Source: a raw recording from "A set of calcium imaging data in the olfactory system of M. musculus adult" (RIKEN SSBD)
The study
A collection of in vivo two-photon GCaMP recordings from the adult mouse olfactory system (sensory neuron cell bodies, their axon terminals in glomeruli, and mitral/tufted cells), made to compare activity during nasal airflow and during odors at several dilutions.

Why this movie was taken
It is trial 3 at airflow rate 300 (probably mL/min) in field anterior3 of a living mouse; other trials cover this field at rates 50 to 300. GCaMP (variant not recorded; brighter when calcium rises) reports mitral/tufted cell dendrites in olfactory bulb glomeruli. Both panels show the same 509 x 509 µm field, 1.99 µm per pixel. Left: fluorescence in gray. Right: dF/F against the mean of 0-9 s (black no change, red +30%, yellow +80%, white +150% or more, blue -25%, cyan -50%). There are 104 frames, 0.429 s apart, from 0.0 to 44.2 s of a 45 s recording, as a 3-frame running mean. Stimulus times are not recorded; airflow onset at about 13 s is only inferred from sampled trials of the series, and the offset is unknown. Motion and bleaching are uncorrected, detector offset is not subtracted, and single sniffs cannot be resolved; fast flicker may be aliasing.

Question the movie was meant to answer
Does mitral/tufted dendrite calcium in the glomeruli change during nasal airflow at this rate, and if so, where, when and in which direction?

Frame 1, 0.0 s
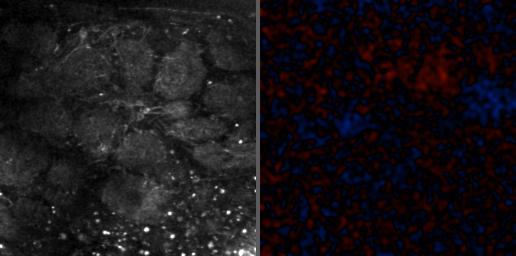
The mitral and tufted cells of the olfactory bulb send apical dendrites into glomeruli, where each tuft meets axons of sensory neurons that express one type of odorant receptor. GCaMP fills these tufts, so the glomeruli stand out as rounded patches of neuropil, many about 70-100 µm wide, with brighter processes threading between them, probably dendrites or the fine processes of superficial tufted cells. The compact bright spots crowded at one edge of the field cannot be identified from this frame.

From other work, sensory axons release glutamate onto these tufts, external tufted cells amplify the input, and periglomerular and short-axon cells inhibit it. Many olfactory sensory neurons also respond to the mechanical pressure of air, so airflow without added odor could either excite or suppress a glomerulus. The experiment tests which of these happens.

The network is now in its resting period, well before the inferred onset. Most tufts sit near their baseline calcium, but one large bright glomerulus is slightly above its mean while one beside it and another farther away are slightly below. Because these weak deviations follow individual glomeruli and differ in sign, they probably reflect spontaneous or breathing-linked activity, though sniff timing cannot be resolved.

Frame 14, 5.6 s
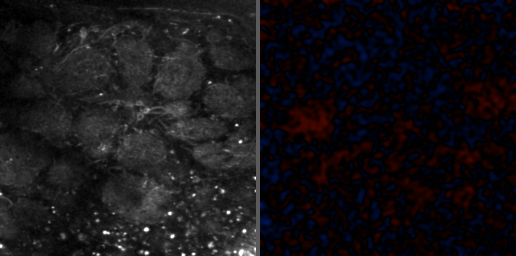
The mitral and tufted cell network is still at rest, with small calcium fluctuations that shift from one glomerulus to another without a lasting rise or fall. The large bright glomerulus that began slightly above its mean loses that excess within about a second, rises weakly again near 3.9 s, then is back near or slightly below baseline. Its neighbour that began low is now slightly high. Around 4.7 s many tufts dip together, and by 5.6 s a dim glomerulus on the far side of the field rises more clearly than the rest, though well under the roughly 30% level.

Because the sign flips within single glomeruli, a fixed difference in drive is unlikely. Probably spontaneous bursts of external tufted cells or breath-by-breath sensory input briefly raise calcium in one tuft at a time, while the shared dip could be breathing-linked or a small focus shift. These fluctuations set the background that an airflow response must exceed and outlast.

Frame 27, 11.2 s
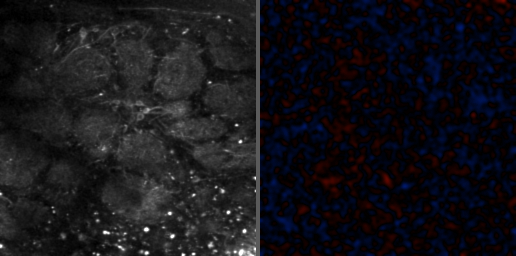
The mitral and tufted cells remain in their resting regime, and the calcium rise that began in the dim glomerulus proves to be a short transient. It peaks at 6.0-6.4 s, at only about 7% averaged over the tuft, and is gone by about 7 s. A small neighbouring glomerulus and one on the opposite side of the field rise more weakly at the peak, amid a faint, widespread increase. At 8.6 s a large round glomerulus dips by about 3%, while a small patch at the border of a central one stays slightly high until about 9.4 s.

The partly shared timing suggests a common drive, such as a breath or a network burst, that each tuft receives with different strength. The tissue is almost perfectly still laterally here, so sideways brain movement is an unlikely cause of either the shared or the local part.

By 11.2 s only weak, patchy deviations remain. Tufts stay within a few percent of their mean even after the baseline window ends, so no sustained airflow response is visible yet, and any bleaching so far is small.

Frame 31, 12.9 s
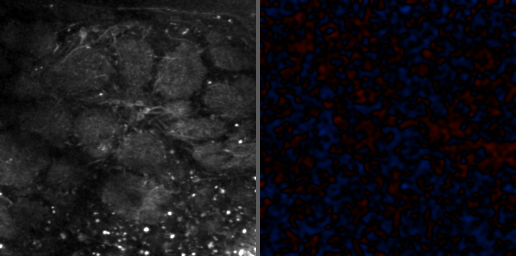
The mitral and tufted cell tufts show another run of weak, brief calcium rises that moves between glomeruli, none above about 10% averaged over a tuft. A small dim glomerulus is slightly high at 11.6 s. The edge of a central round glomerulus peaks near 8% at 12.0 s and has faded by 12.9 s. Two glomeruli next to the large bright one rise by about 3% around 12.4 s, one of them after a slight dip at 11.2 s, and are nearly back to baseline by 12.9 s.

An elongated glomerulus on that side stays 2-3% high from 12.0 to 12.9 s, and the striated one just beyond it is faintly raised too. These last rises barely exceed the resting scatter, and the running mean can spread one brief event over three frames, so this is not yet a sustained response.

Several neighbours rising within about a second suggests shared drive, perhaps a breath. The rises match the spontaneous background in size, although airflow is inferred to start near here. The tissue is laterally steady, so sideways movement does not readily explain them.

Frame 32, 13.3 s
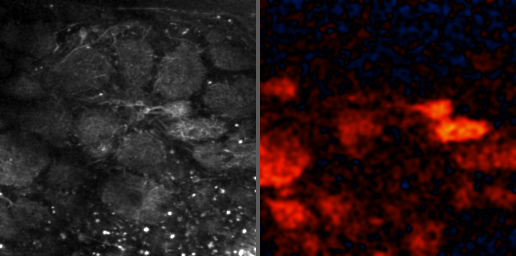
The mitral and tufted cell network leaves its resting regime: within one frame, calcium rises together in a subset of glomeruli, far above the earlier fluctuations. The elongated glomerulus and the small one beside it respond most, at about 40%, and the fluorescence of their tufts brightens visibly. Part of the signal extends from the small glomerulus along an adjoining process, probably a dendrite. The large far-side glomeruli reach about 20-25%, several others rise less, and the row of large glomeruli at the opposite end stays at baseline.

The timing fits the inferred airflow onset, and the near-simultaneous start suggests a shared sensory drive. Probably pressure-sensitive sensory axons, or odor traces carried by the air, release glutamate onto these tufts, and external tufted cells amplify it.

The silent row need not be unresponsive. It lies in a band of the field where almost nothing has changed, as if the scan passed it before the drive arrived. Within the responding band the difference is biological: the glomerulus beside the central one has risen by only about 2% while the elongated one, on nearby scan lines, is at 40%, so tufts differ in latency or early strength. Movement is negligible, the running mean blurs the exact onset, and persistence remains to be seen.

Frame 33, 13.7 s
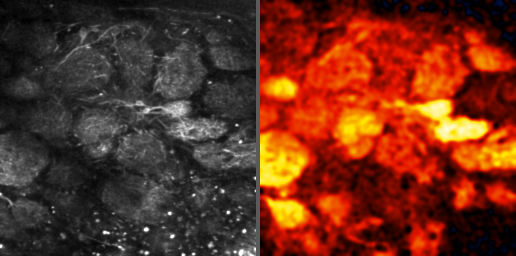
The mitral and tufted cells turn the selective onset into a near field-wide excitation, with calcium rising in most glomeruli within one frame. The elongated glomerulus and its small neighbour still lead, at about 110-120%, and the process joining the small one brightens to about 80%. The central round glomerulus and several on the far side reach about 70-80%. The row of large glomeruli that was at baseline rises to roughly 25-40%, so the earlier selectivity was partly timing. Line-by-line scanning during a fast onset could also create that delay.

Selectivity remains in strength: one glomerulus beyond the small responder and a large one nearer the bright spots rise only about 15%, probably because of weaker sensory input or stronger local inhibition. Such breadth fits airflow pressure activating many receptor types, although trace odors remain possible. The weaker rise between glomeruli may come from intervening dendrites or out-of-focus light. Nothing clearly shows suppression, and persistence is untested.

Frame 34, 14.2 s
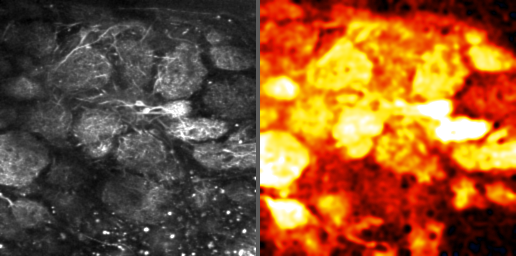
The mitral and tufted cells are now close to their full response, less than a second after it began. The elongated glomerulus and its small neighbour reach about 180-190%, beyond the top of the display scale, and the central and far-side glomeruli about 125-140%. The row of large glomeruli roughly doubles to 60-90%. The process joining the small glomerulus rises with it, as expected if this dendrite belongs to a cell with its tuft there.

The glomerulus beyond the small responder now reaches about 30%, so it is weakly driven rather than unresponsive. The large one nearer the bright spots also rises only modestly, to just over 20%, so the graded order persists, probably reflecting unequal sensory input or local inhibition.

Much of the apparent step-by-step climb comes from the running mean. Undoing it shows the strongest tufts already at their ceiling one frame earlier, while the large row still gains. The biological rise is therefore fast, mostly over within one or two frames, which fits abrupt synchronous sensory glutamate release boosted by external tufted cells; prolonged recurrent build-up is not needed. No tuft is clearly suppressed.

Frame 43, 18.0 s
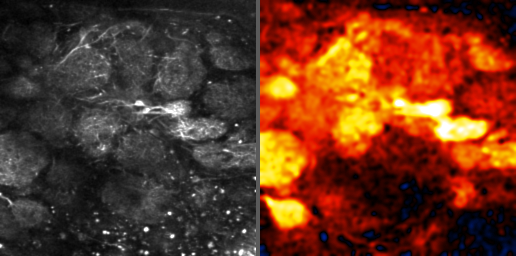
The mitral and tufted cell response peaks near 14.6 s and then decays in almost every tuft, but by very different fractions. The elongated glomerulus and its small neighbour fall from about 200-210% to roughly 120% and 150%; they stay strongest, but they do not hold their peak, because the display scale hides everything above 150%. The central round glomerulus and one member of the large row keep about half of their peak (near 80% and 67%), the other two row members about a third (30-35%). Far-side glomeruli settle to about 75-100%. The glomerulus beside the central one drops from about 85% to 24% by 16.3 s and to 13% by 18.0 s.

Initial strength does not fully predict persistence, since the weakly driven glomerulus beyond the small responder keeps more than half of its modest 43%. Such unequal decay suggests that sensory adaptation or local inhibition differs between glomeruli. With odors, glutamate release onto mitral and tufted dendrites itself adapts differently between glomeruli (PMC8059884), so unequal input alone could produce it. Airflow offset with unequal calcium clearance remains possible.

The large glomerulus nearer the bright spots is almost back to baseline, with a few patches slightly below it by 18.0 s. Bleaching or a focus shift could explain so small a dip.

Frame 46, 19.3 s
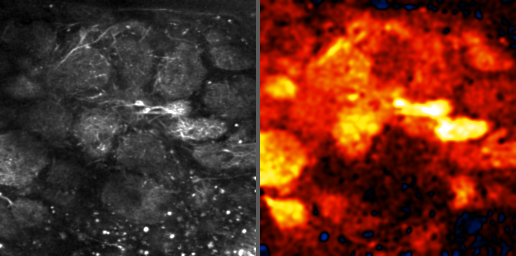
The mitral and tufted cell network keeps losing calcium at different rates, now by a slow slide. The sinking member of the large row falls from about 67% to just under 50%, and the striated glomerulus just beyond the elongated one falls from about 55% to 35%. The small neighbour eases from about 150% to 135% and the elongated glomerulus from about 120% to 115%, so the strongest tufts lose the smallest fraction. The central and large far-side glomeruli sit near 80% until 18.9 s and then begin to slip to about 65-75%.

Because slides and near-plateaus coexist, a single airflow offset seems less likely than continuing drive with tuft-specific adaptation or inhibition, although unequal calcium clearance still cannot be excluded. A process along the border of the sinking row glomerulus stays higher than the tuft, so it may belong to a cell with different input.

The patches slightly below baseline in the large glomerulus nearer the bright spots mostly disappear, which weakens the case for inhibition there.

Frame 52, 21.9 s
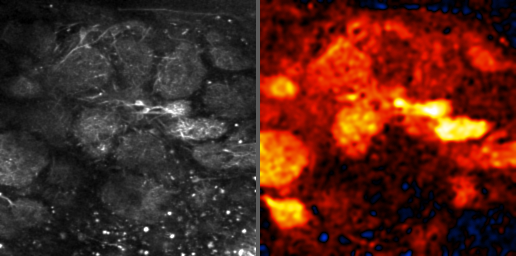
The mitral and tufted cells show a fluctuation on top of the slowly falling response. The central round glomerulus and a large far-side one dip from about 80% to 45-50% around 20.2-20.6 s, then partly recover to about 60% by 21.5 s. The elongated glomerulus dips from about 120% to 92% and its small neighbour from about 150% to 110%, and each regains only some 10-15 points. Renewed rises need new calcium entry, so this supports continuing drive over passive clearance after airflow offset.

The sinking row glomerulus and a smaller one near the field's edge move the other way: both rise slightly to a small maximum at about 20.6 s and fall to about 30-35% by 21.9 s. In the other two trials at this rate the same tufts dip and rise at the same times, whereas resting fluctuations do not repeat, so this pattern is locked to the airflow rather than to free-running breaths. Regular pulsing of the flow, sampled by the slow scan, or a reproducible circuit response could produce it.

The weakly driven glomerulus beyond the small responder drops from about 25% to near 10% by 21.9 s, so its response is also fading. A dim far-side glomerulus sinks to about 20%, probably through adaptation or inhibition.

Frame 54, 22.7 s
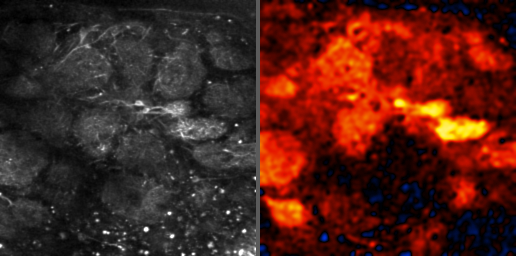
The mitral and tufted cells that had best held their response now lose calcium together, in two even steps over less than a second. The central round glomerulus and the large and smaller far-side ones fall from roughly 55-70% to about 35-50%. The elongated glomerulus and its small neighbour slip from about 100-115% to about 75-85%. This shared fall suggests a reduced excitation, either another trough like that near 20.2-20.6 s or the start of airflow offset. A rebound would favour the first.

The sinking row glomerulus again fails to follow: it holds near 35-40%. A second mismatch strengthens the idea that its input arrives at a different phase, or that it is released from inhibition, and argues against a simple focus shift or field-wide dimming.

Patches slightly below baseline return in the large glomerulus nearer the bright spots. They could mean mild inhibition, but bleaching or drift could produce so small a change.

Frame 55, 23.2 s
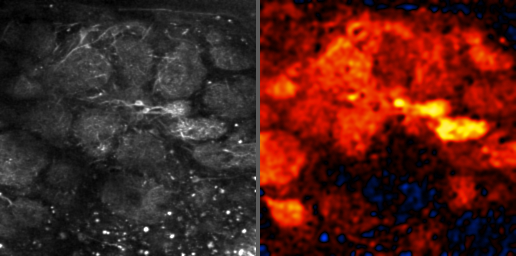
The mitral and tufted cells stop losing calcium together, and the network returns to mixed changes. The elongated glomerulus and its small neighbour hold near 80%, with the adjoining process still high. The central round glomerulus and the large far-side one slip a little further, to roughly 35%. Calcium instead edges up in the weakly driven glomerulus beyond the small responder, from about 12% to 21%, and slightly in part of the large row, although these gains are close to the background flicker.

A complete airflow offset should let calcium keep falling in the strongest tufts, so this pause favours continuing drive, perhaps in a trough of the plateau. There is no clear rebound yet, however, and the running mean could turn one abrupt drop into the earlier even steps.

The below-baseline patches in the large glomerulus nearer the bright spots widen slightly while other tufts stay excited. Local inhibition is possible, but bleaching or a small drift remains an adequate explanation.

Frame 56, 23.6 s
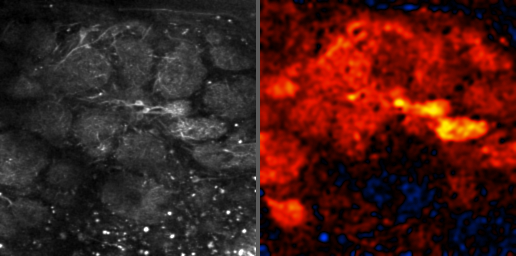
The mitral and tufted cells begin a new shared fall, and this one takes in every tuft. The elongated glomerulus and its small neighbour slip from about 80% to about 60%, the large and smaller far-side glomeruli fall to roughly 25-40%, and the central round one to about 25%. The sinking row glomerulus, which twice failed to follow the others, now drops with them from 38% to about 30%, although the process along its border still stays higher than the tuft.

Each frame averages its neighbours, and undoing that average shows most tufts still near their previous level at 23.6 s, with a sharp drop only in the newest contribution, at about 24.0 s. The drive therefore seems to continue up to this point and then fail at once. A fall that includes the tuft that had been out of step fits waning sensory input, probably airflow offset followed by calcium clearance and GCaMP decay. A deeper trough remains possible.

The below-baseline patches in the large glomerulus nearer the bright spots persist with little change, so inhibition there remains unproven.

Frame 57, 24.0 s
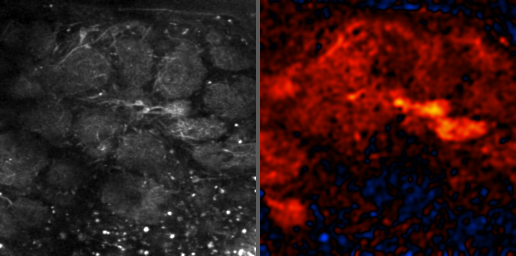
The mitral and tufted cells lose calcium almost everywhere at once, for a second frame running. The elongated glomerulus and its small neighbour drop from about 60% to roughly 35% and 50%, and the adjoining process and the bright knot along it fall with them. The large row, the central round glomerulus and most far-side tufts sink to around 10-20%. The process bordering the sinking row glomerulus dims too, but stays above the tuft.

Strong and weak tufts lose roughly similar fractions of their remaining signal, as expected if a shared drive has stopped and calcium clearance plus GCaMP decay now set the pace. Allowing for the running mean, the break falls between 23.6 and 24.0 s, about ten seconds after onset, which makes airflow offset then more likely than tuft-specific adaptation.

Below-baseline patches spread slightly, reaching the edge of the glomerulus beside the central one. Post-stimulus inhibition is possible, but bleaching revealed as excitation fades would look similar.

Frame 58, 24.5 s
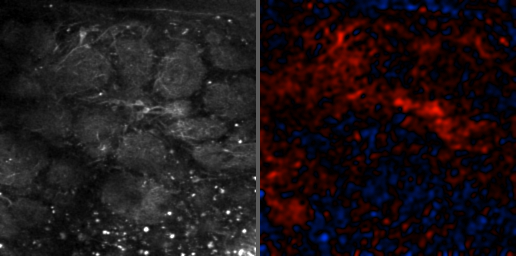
The mitral and tufted cells have now lost most of their airflow response. The elongated glomerulus drops from about 36% to 10%, and its small neighbour and the bright knot on the adjoining process fall to about 20%. The central round glomerulus and most of the large row come close to baseline, while one far-side glomerulus keeps about 10% and the process bordering the sinking row member somewhat more.

Such a rapid, shared collapse fits sensory drive ending at 23.6-24.0 s. With the running mean undone, the strongest tufts lose roughly half to two-thirds of what remains in each frame, a pace that calcium extrusion and GCaMP decay could set alone, so added inhibition is possible but not needed.

Below-baseline patches now spread through the weakly driven glomerulus beyond the small responder and nearby tufts. Post-stimulus inhibition is possible, but they are faint and scattered, so noise, bleaching or a small focus shift could also explain them.

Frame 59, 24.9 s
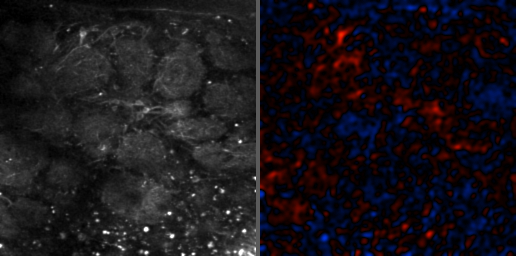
The mitral and tufted cells have nearly finished clearing the airflow response, and a few tufts now pass below their resting calcium. The elongated glomerulus is within about 2% of rest and its small neighbour near 10%, with the knot on the adjoining process fading too. An excess of about 5% remains in the far-side glomeruli and part of the sinking row member. The brightest stretch of process bordering that tuft barely changes at about 25%, which suggests a cell with different input or slower clearance.

The weakly driven glomerulus beyond the small responder and the central round glomerulus, which airflow had strongly excited, dip together to about -5%, and the next member of the large row dips in patches. These dips follow tuft outlines, so scattered noise does not cover them. Withdrawal of resting sensory drive or inhibition from periglomerular or short-axon cells could cause them; with odors, suppression of mitral and tufted calcium is nearly always matched by reduced glutamate input (PMC8059884). But they are small, similar dips occurred at rest, and bleaching or a focus shift remains possible, so persistence must decide.

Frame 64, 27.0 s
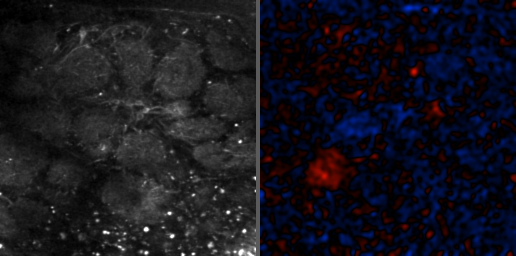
The mitral and tufted cells finish clearing the airflow response, while one small dim glomerulus starts to gain calcium on its own. Its tuft is only slightly and patchily raised at 25.3 s, then fills in over about 1.7 s to roughly 13% by 27.0 s. A rise confined to one tuft needs new calcium entry, so it is not leftover response. The same tuft also rises as the response period ends in other trials of this field, at this and lower rates, so a chance spontaneous burst is unlikely; a delayed response to airflow ending or release from inhibition fits better.

The central round glomerulus stays below its resting level throughout, deepest at about -9% near 26.6 s. That persistence favours suppression or withdrawn resting drive, although the dips now spreading faintly across the field could include bleaching or a focus shift. The weakly driven glomerulus beyond the small responder largely loses its dip, so suppression there is doubtful.

The process bordering the sinking row glomerulus fades to about 10%, close to the bright edge that a tissue displacement of about 0.6 µm would leave there. The small responder keeps a weak excess, while part of its adjoining process falls slightly below baseline; such displacement could cause part of this too, so it says little about whether they share a cell.

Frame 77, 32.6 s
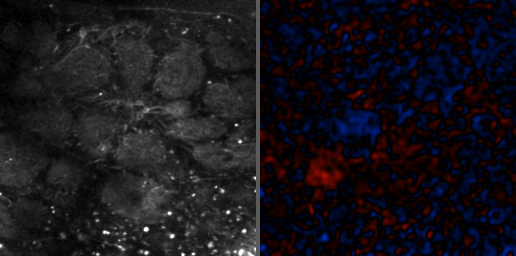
The mitral and tufted cells settle into a slow aftermath of the airflow response, with two nearby glomeruli holding lasting calcium changes of opposite sign. The small dim glomerulus that rose alone is fullest around 27.5-27.9 s, at about 16%, then declines gradually but stays raised by about 11% at 32.6 s. More than five seconds of elevation far outlasts the resting transients, so a delayed off-response or release from inhibition fits better than one spontaneous burst. In other mouse recordings some cells around glomeruli respond to odor offset (PMC3578271).

The central round glomerulus stays 6-8% below its resting level throughout, while most tufts hover near baseline. Field-wide bleaching would not single it out, and the small sideways displacement predicts no dip there, so prolonged inhibition or withdrawn resting drive is possible. A lasting focus shift could also contribute, because the dip is flat and is about twice as deep in a repeat trial whose bright spots also dim more. Inhibition between these neighbours is possible but untested.

The small responder loses its last excess by about 28 s, and the glomerulus beside the central one gains only a faint, patchy rise of 2-5% from about 30 s, close to background flicker.

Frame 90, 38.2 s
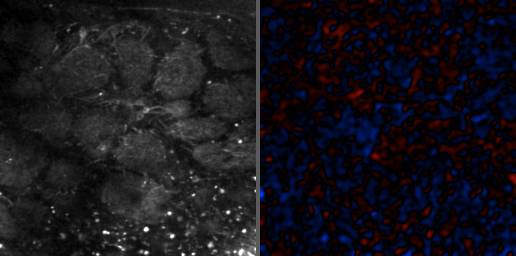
The mitral and tufted cells bring the slow aftermath of the airflow response close to rest, with the excited tuft recovering before the suppressed one. The small dim glomerulus loses much of its excess between 32.6 and 33.5 s, from about 11% to 5%, keeps a faint rise until about 35.2 s, and is near baseline by about 37.5 s. About ten seconds of elevation that then ends fits a delayed off-response or release from inhibition better than drift.

The central round glomerulus stays clearly below rest until about 36.5 s, then recovers only slightly, to about -5%. This would suit slowly waning inhibition or returning resting drive. However, a fixed paired rise and dip at a bright spot nearby matches a tissue displacement of about 0.7 µm. That sideways shift cannot make the dip itself, but a focus change that came with it could.

The glomerulus beside the central one fills in weakly, to about 5%, at 32.6-34.3 s and then fades patchily, probably from spontaneous or breath-linked drive. One large row member dips by about 4% at 35.2-36.5 s and largely recovers by 37.3 s, like the resting fluctuations.

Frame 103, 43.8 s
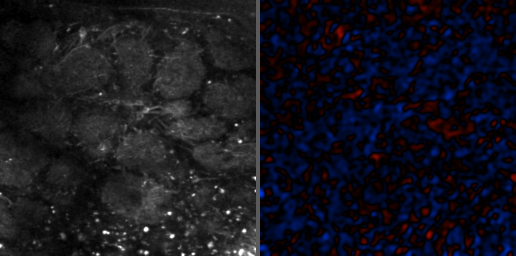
The mitral and tufted cells are back in their resting regime, and the tufts that airflow drove hardest now show a very small rise. Calcium lifts in patches of the elongated glomerulus and its small neighbour from about 42 s, fills more of the elongated tuft at 42.9 s and persists at 43.8 s, at only 2-3% averaged over the tuft, the size of its resting fluctuations. The striated glomerulus and part of the large row rise faintly with them, then fade. Shared timing suggests a breath or network burst, but noise of this size cannot be excluded.

The central round glomerulus stays about 3-5% below rest, and another row member dips by about 4-5% from 39.1 s onward. Lasting inhibition is possible, but the dips are becoming widespread, the average field is about 1% low, and fixed bright-dark edges persist along processes, so bleaching and displacement with a focus change now look at least as likely.

Overall, airflow probably drove a broad, graded excitation lasting about ten seconds, with late suppression remaining uncertain.

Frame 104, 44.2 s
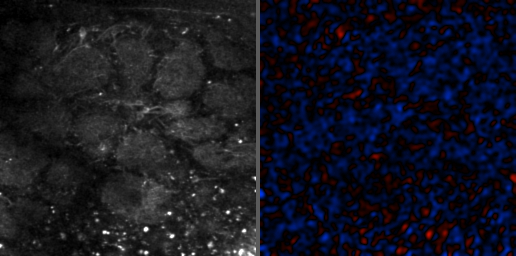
The mitral and tufted cell tufts of the elongated glomerulus are losing the small late calcium rise. The signal that filled much of this tuft at 43.8 s breaks into a few weak patches and its average returns to baseline, and its small neighbour also fades slightly. The rise lasted about two seconds and never exceeded about 3%, so it belongs with the resting fluctuations rather than a renewed airflow response. The running mean leaves its exact end uncertain.

Elsewhere the network is unchanged. The faint deficit remains spread across many glomeruli and the spaces between them, which suits bleaching or a small focus shift better than inhibition of particular tufts. The strongest responders therefore end near their resting calcium, with no lasting excitation after the broad airflow response.

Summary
Mitral and tufted cells receive sensory axon input in glomeruli, where external tufted cells probably amplify it and local interneurons inhibit it. From 0 to 12.9 s, tufts showed only brief calcium fluctuations, all under about 10%. At 13.3 s calcium rose abruptly, led by the elongated glomerulus and its small neighbour. The rise spread almost field-wide by 13.7 s and peaked near 14.6 s, when the strongest tufts reached about 200%. Every tuft then lost calcium, by different fractions: by 18.0 s the strongest pair kept 60-75% of their peak, while the glomerulus beside the central one had fallen from 85% to 13%. A dip and partial recovery at 20.2-21.5 s, repeated at the same time in two other trials at this rate, showed continuing drive. Calcium collapsed between 23.6 and 24.9 s, probably after airflow stopped at 23.6-24.0 s. A dim glomerulus then rose alone to about 16% and stayed raised until about 35 s. By 44.2 s no lasting excitation remained, only a faint deficit that suits bleaching or a focus shift.

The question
Yes: calcium increases across most glomeruli, in graded strength, from about 13.3 s until 24-25 s. The elongated glomerulus and its small neighbour respond most. The large one nearer the bright spots (about 26%) and the one beyond the small responder (about 43%) are among the weakest. No glomerulus is clearly suppressed during the early, strong response; later dips are small and uncertain. The movie answers where and in which direction clearly. It answers when only partly, because stimulus times are missing and the running mean blurs edges. It cannot separate pressure from trace odor. In the sampled trials of the same field the onset was similar at 50 to 300, but the field-average response at 18-23 s was about 22-24% at 300, 14% at 200 and near zero at 50 and 100, so rate seems to set how well the excitation lasts.

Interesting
1. Persistence differs between glomeruli: the one beside the central one lost about 70% of its peak within two seconds, while the small responder kept most of its own. This could mean unequal adaptation or inhibition. The difference is clear, its cause is not; with odors, glutamate input itself adapts differently between glomeruli (PMC8059884). Image glutamate release and sensory terminals alongside tufts, then block presynaptic inhibition with GABA-B antagonists.

2. The dim glomerulus rose as the main response ended, from about 25 s to 35 s. Similar late rises occurred in all five other trials examined, including low rates, so it is probably a real off-response or rebound from inhibition. Repeat with recorded valve times and varied airflow durations.

3. The central round glomerulus, which airflow had excited, stayed 5-9% low for over ten seconds afterwards. This could be inhibition or withdrawn resting drive. Confidence is low: across six trials the dip deepened where bright spots also dimmed, as a focus shift would give, although the sideways displacement (about 0.7 µm) cannot produce it. Test with axial motion correction, no-airflow trials and recorded breathing.

